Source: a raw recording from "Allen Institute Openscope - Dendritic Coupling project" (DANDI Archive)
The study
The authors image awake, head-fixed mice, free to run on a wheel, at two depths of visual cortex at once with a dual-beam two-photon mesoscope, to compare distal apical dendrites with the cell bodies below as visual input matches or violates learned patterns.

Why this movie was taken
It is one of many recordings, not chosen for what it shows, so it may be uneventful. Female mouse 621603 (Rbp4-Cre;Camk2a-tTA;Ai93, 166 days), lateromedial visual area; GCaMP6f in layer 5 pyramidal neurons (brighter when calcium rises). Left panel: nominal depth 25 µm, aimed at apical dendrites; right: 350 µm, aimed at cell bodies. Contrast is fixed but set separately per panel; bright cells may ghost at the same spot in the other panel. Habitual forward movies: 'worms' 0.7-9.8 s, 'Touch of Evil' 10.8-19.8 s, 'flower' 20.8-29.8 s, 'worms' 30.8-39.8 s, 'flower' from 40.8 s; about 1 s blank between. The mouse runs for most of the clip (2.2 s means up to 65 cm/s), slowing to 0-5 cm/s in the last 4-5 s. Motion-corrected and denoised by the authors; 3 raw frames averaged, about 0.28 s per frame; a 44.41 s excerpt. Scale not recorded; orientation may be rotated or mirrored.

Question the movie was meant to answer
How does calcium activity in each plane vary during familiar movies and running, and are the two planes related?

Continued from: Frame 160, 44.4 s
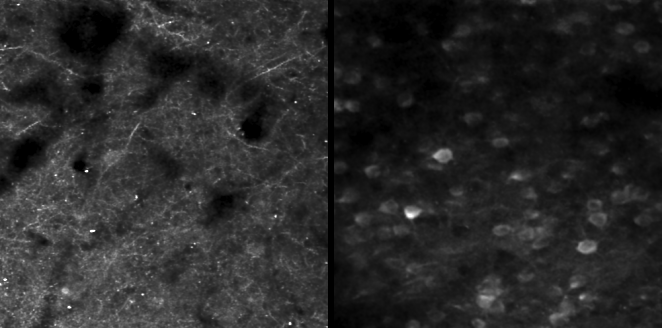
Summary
Layer 5 pyramidal neurons receive much of their feedforward and local drive near the soma, and feedback on tufts in layer 1. GCaMP6f reports calcium entering both compartments, through spikes or dendritic events. Throughout the clip, deep somata fire sparsely and in turn, probably in short bursts, over a mostly steady population. One pyramidal cell flares in most parts of the clip (8.1, 10.3, 11.5, 18.4, 19.6, 21.5, 26.8, 29.9, 37.7-39.9, 44.1 s), a mid-field cell flares seven times, and another bursts at least twice (34.6 and 36.0 s).

Layer 1 instead alternates between quiet spells and brief events in which separate dendrites light up together: 1.7-2.5, 3.6, 8.1, 10.6-11.7, 18.2, 20.7, 22.1, 24.6 and, less widely, 30.7-31.3 s. Most clear within about a second, faster than somata, as reported for layer 5 neurons elsewhere (PMC6974354). As the mouse slows, both planes are still active together at 43.9-44.4 s, so fast running is not required.

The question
The movie answers partly. Each plane varies clearly: sparse, staggered somatic activity and intermittent layer 1 events, some within movies and some in blanks. No population-wide response to movie onset appears. Running speed relates only weakly to either plane, and slowing comes only at the end.

The planes are related. With ghosts masked, layer 1 activity and summed somatic activity correlate at about 0.55, higher than at any of 140 time shifts; another mouse, and this mouse two days later, also show more correlation than shifted timing gives. Chance is therefore unlikely, while shared input, brain state and coupling within cells all remain possible. The link is loose: somata fire while layer 1 is quiet (5.3-7.5, 14.5-16, 36.0, 40.5-41.6 s), and dendrites light up without a comparable new somatic flare (30.7-31.3 s). In primary visual cortex, many somatic events fade before the tuft whereas nearly all tuft events reach the soma (PMC6974354), so dendrites seen alone here probably belong to somata outside the field. Soft layer 1 patches are ghosts.

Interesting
1. Two somata have probable tuft branches in view. The mid-field soma's six strongest flares (2.5, 4.7, 8.1, 13.7, 22.1, 24.6 s), and its last at 44.4 s, each come with the same sharp layer 1 segments. Branches chosen from one half of the clip predict the soma in the other half (r 0.74-0.87). The recurrently flaring pyramidal cell is matched by crossed branches near a field corner at 8.1, 10.3, 11.5, 18.4 and 19.6 s, but weakly at 21.5 s and hardly at 26.8, 29.9 or 37.7 s, so its coupling may vary. Confidence is moderate; other cells sharing input could look alike. Test: trace both cells in a z-stack with sparse labelling.

2. A wedge-shaped soma is bright around four of five movie transitions (0.3-2.2, 10.3-12.3, 20.4-22.1, 39.7-41.9 s) and little otherwise, but not near 30 s. Probably the same cell, two days later, was bright around three of five. Layer 1 also lights up around 10.1-10.9, 20.1-20.7 and 30.7-31.3 s, but not evidently at 40.8 s, and its overall timing is no better locked to movie ends than to many other times. This could be an offset or anticipatory signal in some cells. Confidence is low to moderate for the soma, low for layer 1. Test: many repeats with varied or omitted blanks, sorted by running and pupil size.

3. A near-parallel pair of dendrites brightens together at 3.6-3.9, about 12.0 and 21.8-22.1 s, sometimes apart from wider events. They could be sister branches or two cells sharing input. Joint activity is clear; its cause is not. Likewise, a crescent-shaped soma flares with its touching mid-field neighbour at 2.8, 4.7 and 22.1 s, but alone at 12.6 s, and the neighbour flares alone at 8.1 s, so they are two cells. Test: correlate these pairs over the full session after demixing their signals.

